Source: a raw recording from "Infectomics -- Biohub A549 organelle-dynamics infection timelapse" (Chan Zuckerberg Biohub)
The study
The archive films live human lung adenocarcinoma A549 cells carrying fluorescent reporters, with or without flavivirus, on a combined label-free and light-sheet microscope, to follow organelles during infection. With this marker there are 16 Zika fields (well B3) and 4 uninfected control fields (well A3).

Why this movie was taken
It is one Zika field (MOI 5) of that collection, not chosen for any event; fields of one well may overlap. Left, light-sheet fluorescence: green, TOMM20 (mitochondria; the archive labels the well G3BP1, and TOMM20 is inferred from the plate name and signal pattern); magenta, pAL17, a viral infection reporter. From general knowledge, not the record, such sensors are anchored in the endoplasmic reticulum and move into the nucleus when cut by the viral protease. Right, label-free phase of the same field, one plane. 67 frames, 30 min apart, 3 to 36 h after infection (taking the archive's time as the first frame); 0.227 µm per pixel. Fluorescence is a projection that may miss part of the cell depth, shown at gamma 0.7 with fixed contrast; the brightest parts can saturate. Bleaching, drift and focus are uncorrected.

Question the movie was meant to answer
Do reporter distribution, mitochondria and cell appearance change over these hours after Zika is added, and if so when and in which cells?

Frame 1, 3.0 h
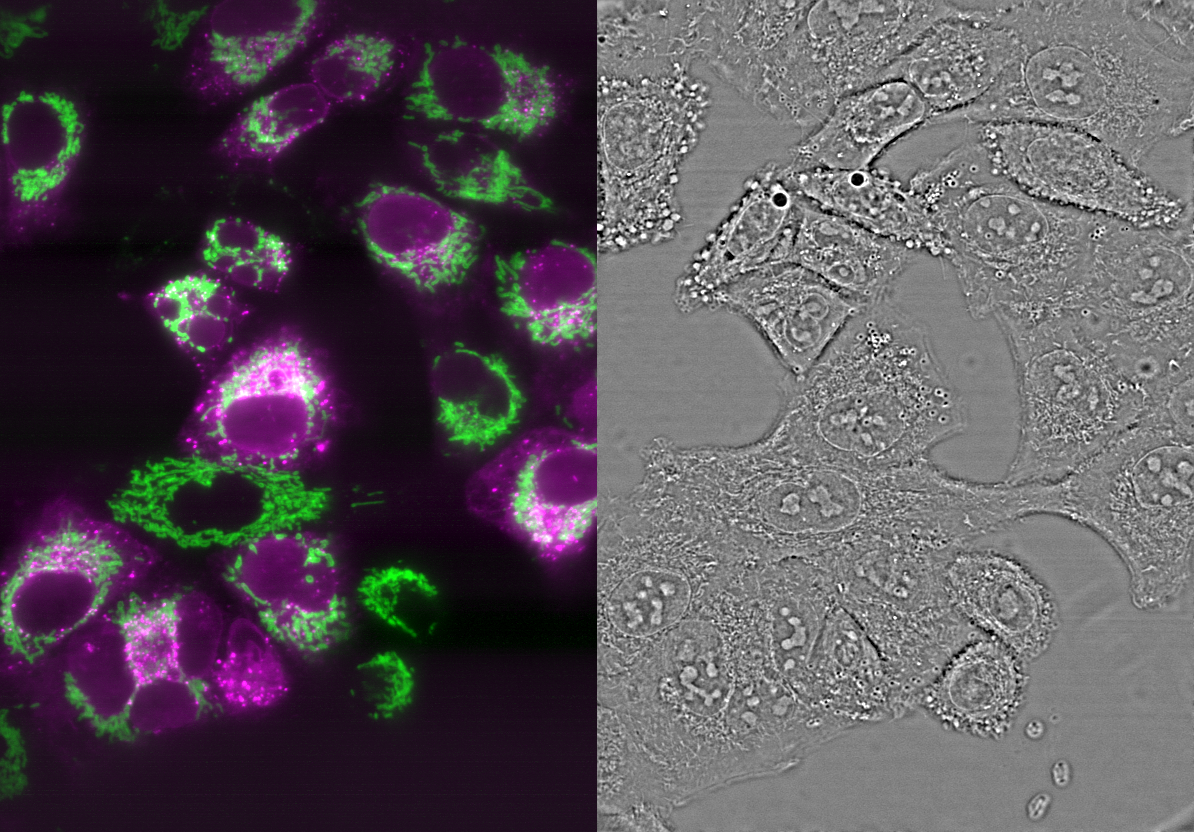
These A549 lung epithelial cells have been exposed to Zika virus, which enters by endocytosis and releases an RNA genome that is translated at the endoplasmic reticulum (ER) into one polyprotein. The viral protease NS2B-NS3, working with host enzymes, cuts that polyprotein apart, and should also cut pAL17 from its ER anchor so that it accumulates in the nucleus. Replication remodels the same ER, which contacts mitochondria, so TOMM20 on the mitochondrial outer membrane shows whether that network holds its shape.

At 3 h little viral protease is expected, and most cells look uninfected. Mitochondria form threads around the nucleus, most extended in a spindle-shaped cell with almost no pAL17, which therefore cannot report infection well. Where pAL17 is expressed, levels differ widely; the brightest cells hold it beside the nucleus and in puncta, as expected for ER plus perhaps aggregates or lysosomes. Several nuclei already carry a dim, even signal, probably baseline leak or out-of-focus light, so only a later rise would suggest cleavage.

Phase, from differences in refractive index, shows spread cells with clear nucleoli. A few cells are already contracted with beaded edges, and two small ones have clumped mitochondria around round voids; this may be pre-existing stress rather than infection.

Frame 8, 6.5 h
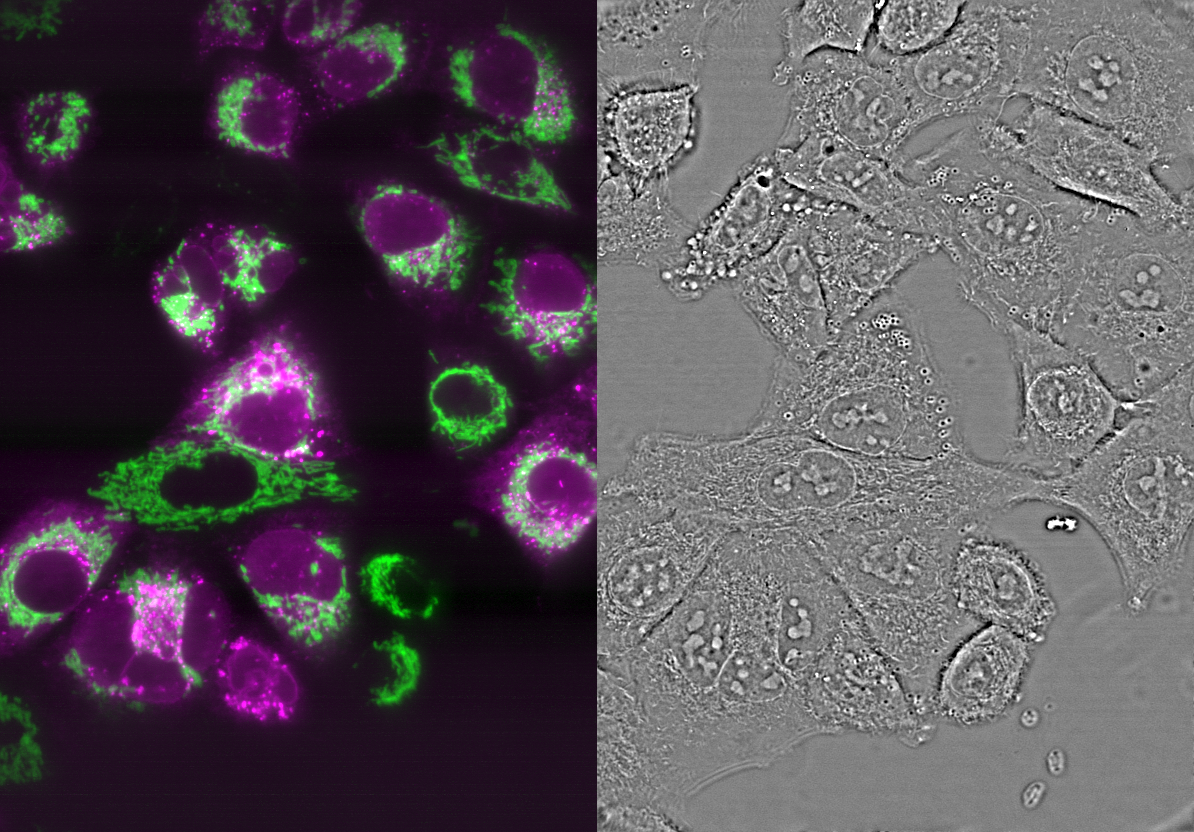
Between 3 and 6.5 h the cells change shape and move, but viral protease activity is not yet evident: pAL17 stays beside the nucleus and in puncta in the brightest cells, and no nucleus gains signal beyond its starting haze. That fits the viral proteins being too scarce so far for detectable cleavage. The spindle-shaped cell keeps its mitochondrial threads.

Contraction is partly reversible. A small pAL17-bright cell in the lower cluster turned granular and beaded around 4 to 5 h, then spread again, and the two small cells with clumped mitochondria have flattened. This favours passing cytoskeletal tension over committed death. Elsewhere one cell drew in, its mitochondria going from a one-sided crescent to a ring around the nucleus, and another at the left edge of the group shrank.

At the top edge, a cell rounded at 5.5 h, blebbed at 6 h, and was replaced by two adjoining cells: probably a division, although chromosomes were not resolved. Uninfected A549 cells from a parallel well also contract, bead and divide, so none of this needs Zika.

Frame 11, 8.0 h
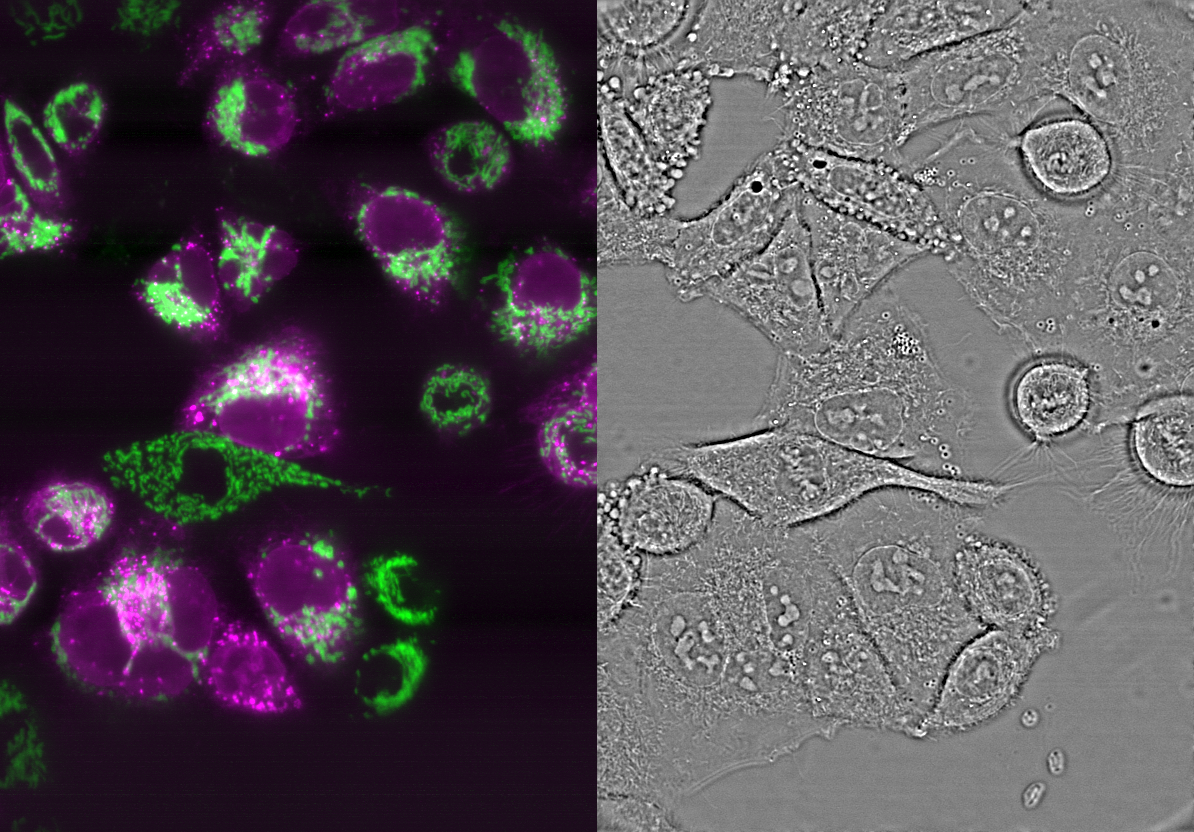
Several cells are entering or completing mitosis, so the infection has not yet halted the cell cycle here. A pAL17-bright cell at the left edge loses its clear nuclear outline as mitochondria spread across it at 7 h, splits at 7.5 h and leaves two separate daughters by 8 h. A rounded TOMM20-labelled cell above also becomes a pair by 7.5 h. Three others round up on retraction fibres or thin tethers, which would preserve adhesion sites for respreading. In the right-edge cell, pAL17 mixes through the cell as the nuclear boundary disappears, probably envelope breakdown, so this shift should not be read as protease activity.

The spindle-shaped cell narrows at 8 h while its mitochondrial threads shorten into fragments; mitotic fission is likely, though stress or infection remains possible. The earlier crescent-to-ring contraction now looks like preparation for division rather than simple tension. Surface beading still comes and goes in neighbours, and no interphase nucleus clearly gains pAL17.

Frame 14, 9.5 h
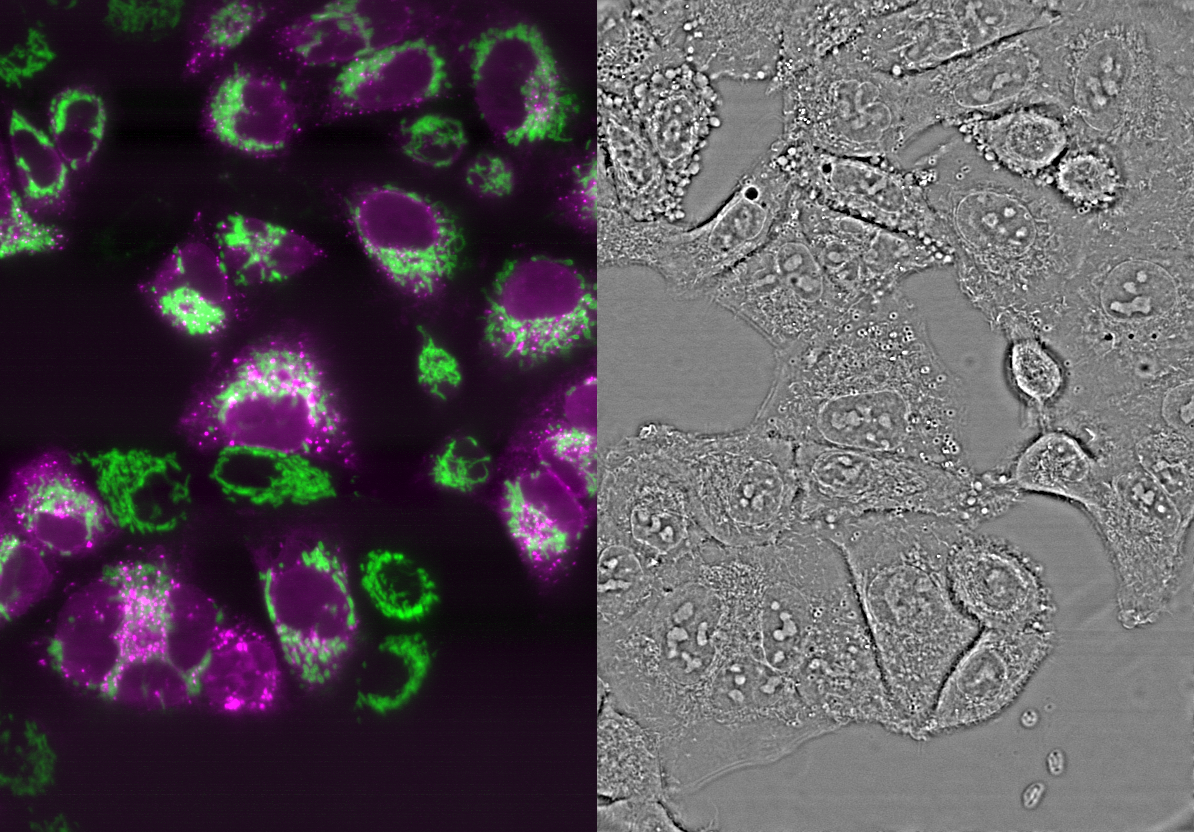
The cells caught in mitosis at 8 h complete division, so Zika exposure is still not blocking the cell cycle here. The spindle-shaped cell pinches into two beaded halves at 8.5 h, and by 9 h its daughters have flattened and carry long mitochondrial threads again. This quick return from fragments to threads strongly favours mitotic fission (known elsewhere to be driven by Drp1) followed by re-fusion, over stress or infection.

The three rounded cells also divide. The right-edge cell's daughters spread by 8.5 to 9 h, showing paired nuclei with pAL17 beside and within them. That nuclear signal resembles neighbours' baseline and probably reflects reporter trapped or imported as envelopes reformed, not cleavage. The other two pairs stay compact and partly beaded, one joined by a thin strand at 9.5 h, perhaps a midbody bridge, so respreading speed varies.

The pAL17-bright daughters at the left edge flatten too. Non-dividing cells show no clear nuclear pAL17 rise or mitochondrial collapse, so detectable protease activity remains absent.

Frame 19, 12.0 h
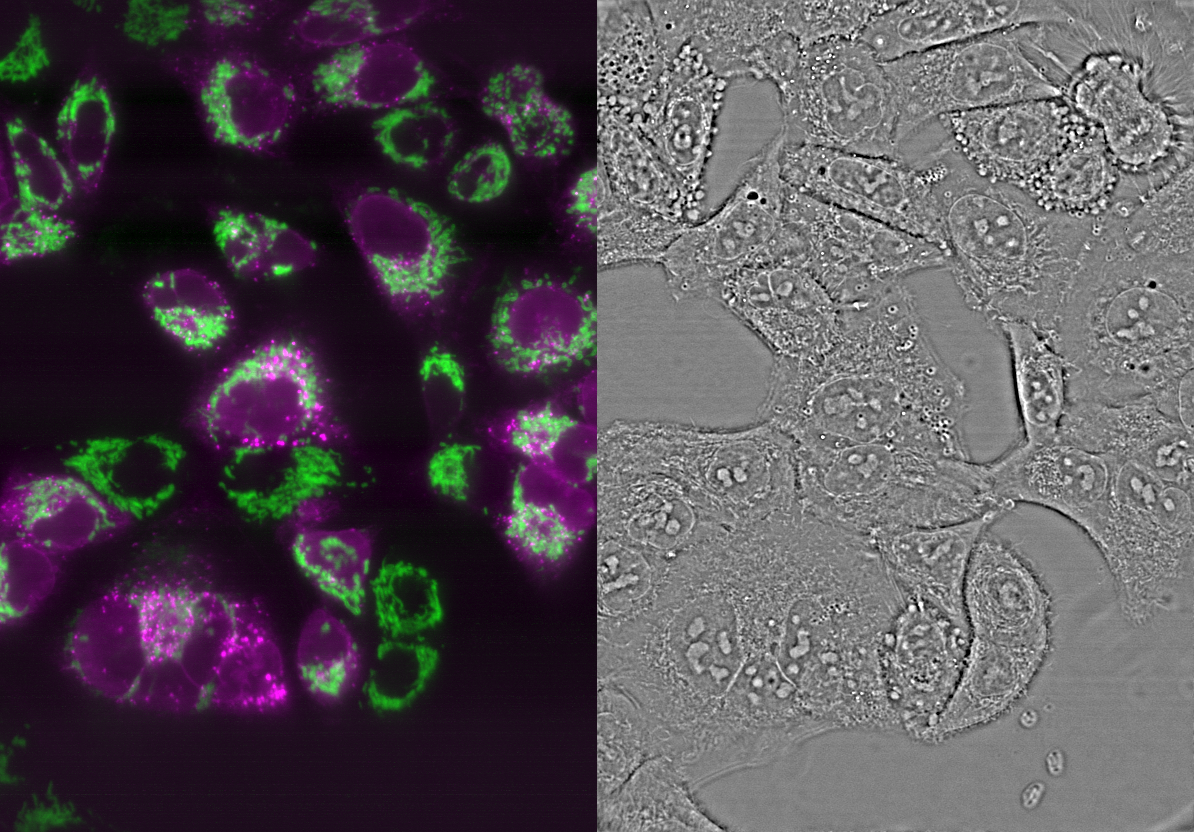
Cells keep cycling through mitosis at 12 h, so Zika exposure has still not stopped division here, and viral protease activity remains undetected. The pAL17-positive cell beside the large multinucleate-looking cell draws in at 10 h and rounds at 10.5 h, its mitochondria breaking into short pieces scattered through the cytoplasm, and it is two cells by 11 h. By 12 h one daughter has flattened while its sister is still beaded. Their nuclei contain pAL17, but the mother's nucleus already did at 9.5 h, so this probably reflects reporter returning as nuclei reform rather than new cleavage.

A second large cell near the top right loses its nuclear outline at 11.5 h and is pinched into a dumbbell by 12 h, with retraction fibres still anchoring it. Its dispersed mitochondria would help both daughters inherit a share.

The earlier compact pairs are respreading, although the upper pair remains beaded. Non-dividing cells show no convincing nuclear pAL17 rise or mitochondrial collapse.

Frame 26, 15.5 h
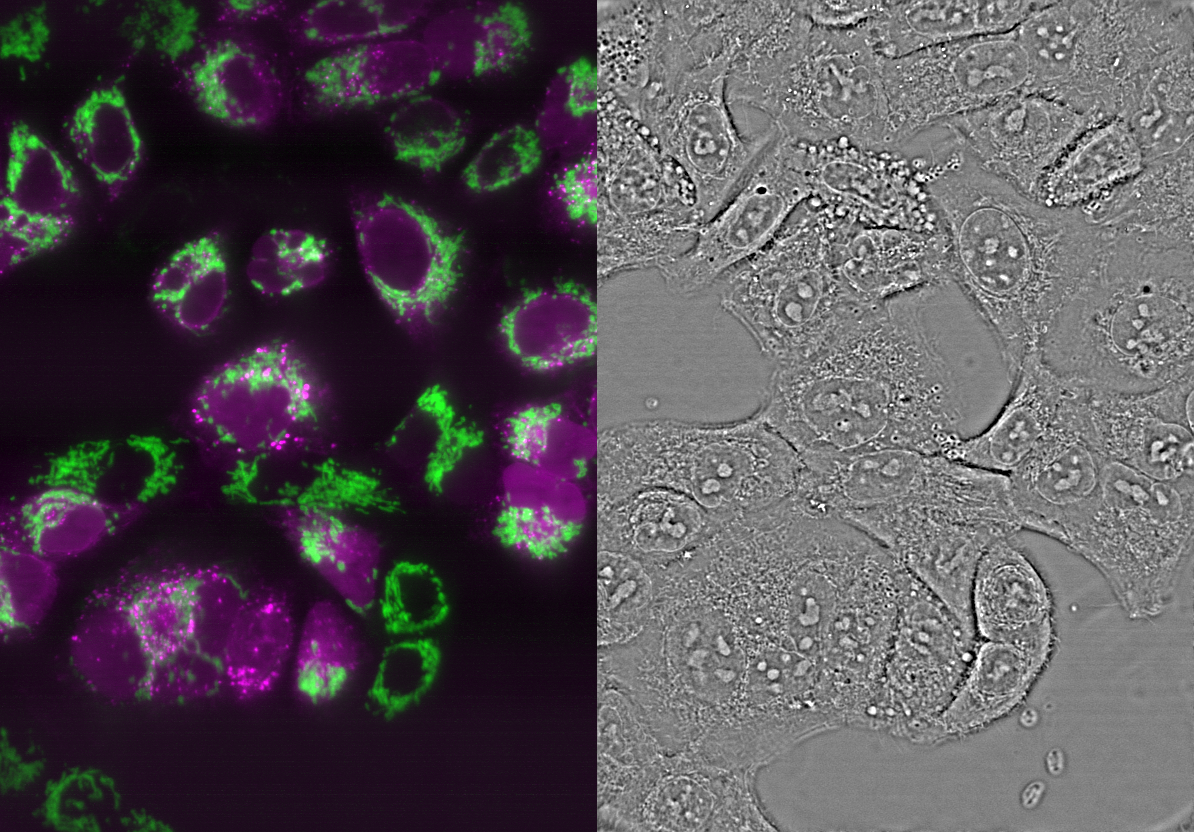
The first viral protease activity is probably appearing. In the right-edge cluster the lower cell's nucleus, steady for hours after its division, brightens from about 13.5 h and by 15.5 h holds even pAL17 about 1.4 times as strong as before; its probable sister's nucleus fills too. Release of the reporter from the ER and import would do this. Uninfected A549 nuclei dim slowly over these hours instead, and the delay of about five hours after division argues against simple post-mitotic import. Of the two daughters beside the multinucleate-looking cell, the upper one's nucleus does not change, and the lower one's extra signal also covers its mitochondria, so greater cell thickness is likelier there. Most other nuclei stay near baseline.

The dumbbell cell completes division by 12.5 h and its daughters flatten by 13 h, their nuclei still faint. The beaded daughter near the multinucleate-looking cell smooths out, so recovery after division remains intact. In the gap, the two compact sisters born at about 8.5 h spread until their mitochondria lie end to end from 14 h, which is contact between cells, not collapse. A cell without detectable reporter contracts and beads from 15 h, a change also seen earlier in cells that recovered, so not evidence of viral killing.

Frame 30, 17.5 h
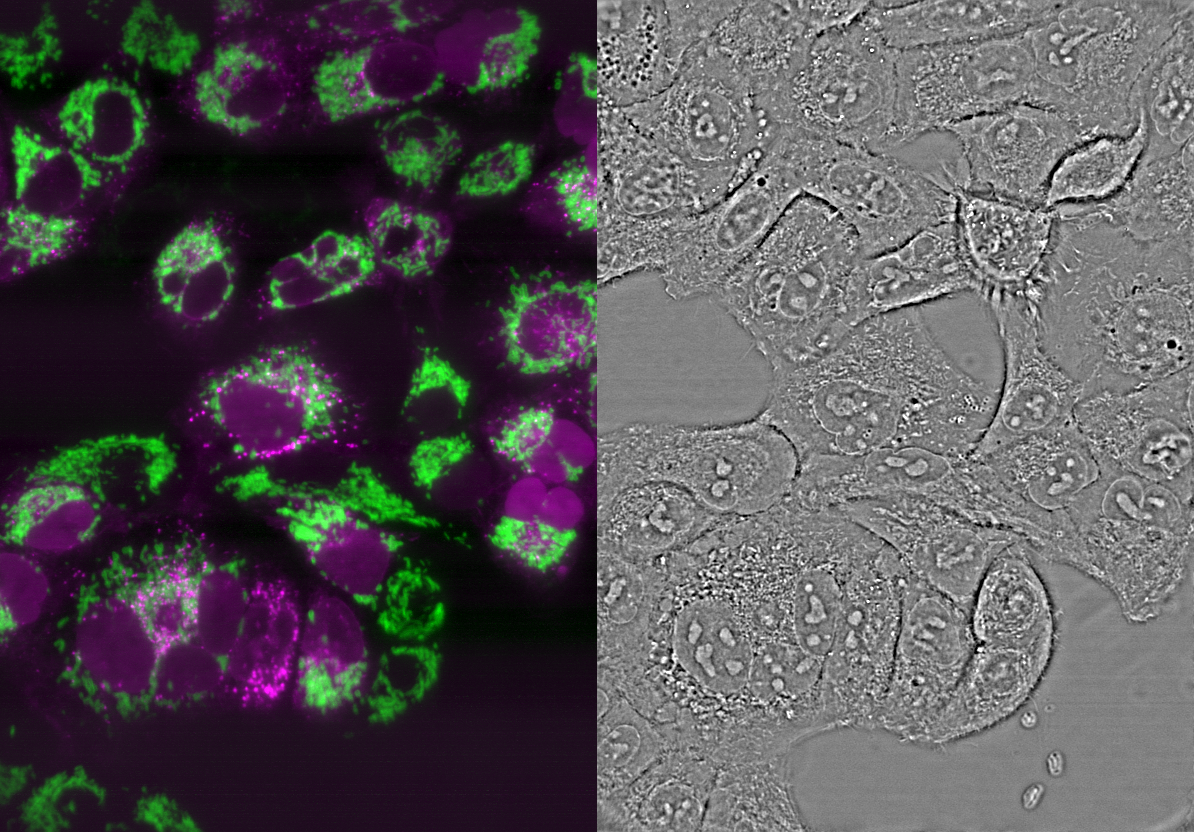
The case for viral protease activity strengthens in the right-edge cluster. The lower cell's nucleus gains about another third in pAL17 by 17.5 h and its neighbour's stays evenly filled, as continued release from the ER and import into the nucleus would produce. Reporter among the mitochondria fades at the same time, but it also fades in uninfected cells, so the rising nucleus is the better sign. The lower nucleus, already two-lobed at about 11.5 h, becomes more deeply so, for reasons the movie does not resolve. The upper dumbbell daughter, near the top right, also gains nuclear reporter slowly, while the left-edge sisters' nuclei remain level. Of the two daughters beside the multinucleate-looking cell, the lower one's nucleus dims as it flattens, so its earlier brightness was probably thickness.

In the multinucleate-looking cell, mitochondria spread outward from between the nuclei as shorter pieces and ring a rounded pocket there.

A large cell near the centre, spread until 16.5 h, contracts by 17 h and rounds on retraction fibres by 17.5 h. Its nuclear outline is gone and its short mitochondria surround a clear centre, so it is probably in mitosis. Beaded cells above it smooth out again.

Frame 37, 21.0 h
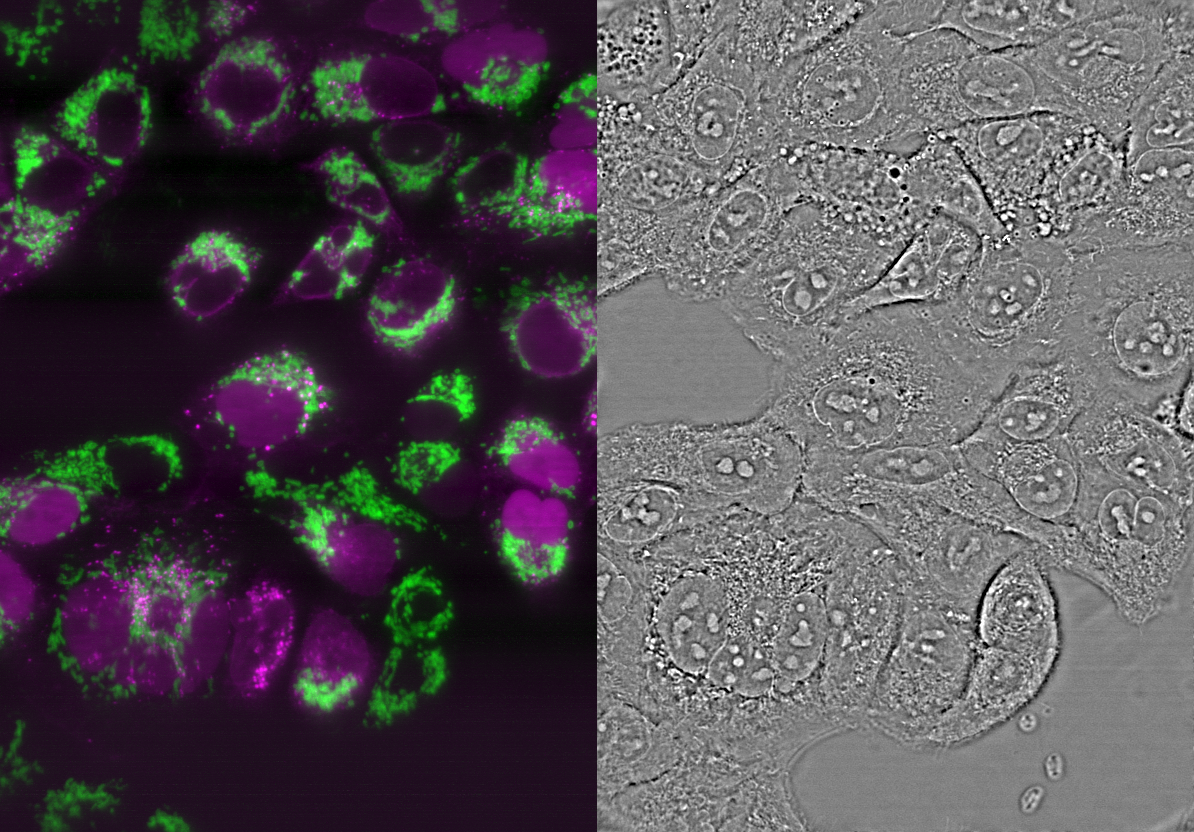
Probable viral protease activity spreads to more nuclei, again mostly in cells that divided hours earlier. The two left-edge sisters, steady since their birth by 8 h, brighten together about 1.6-fold between 17.5 and 19.5 h, and both dumbbell daughters near the top right now have evenly filled nuclei. Another strongly filled nucleus appears at the right edge from 19 h. A rise ten hours after the left-edge division fits cleavage and import, not nuclei simply re-forming. In the large central cell, not seen dividing, the nucleus gains about a third between 17.5 and 20 h while puncta thin out. This is weaker evidence, because its nucleus only returns to about its starting level and puncta also fade in uninfected cells. In its neighbour near the right edge, mitochondria and puncta move off the nucleus, which does not clearly fill. A narrow cell beside the multinucleate-looking cell keeps its bright puncta.

The rounded cell was indeed mitotic. It pinches into two by 19 h, and by 20 h the lower daughter has spread, with mitochondria around a re-formed nucleus; its sister stays narrow. Neither nucleus fills strongly, so division alone need not produce that signal.

The right-edge cell's mitochondria curve around a pocket beneath its lobed nucleus from about 19.5 h. No cell clearly dies.

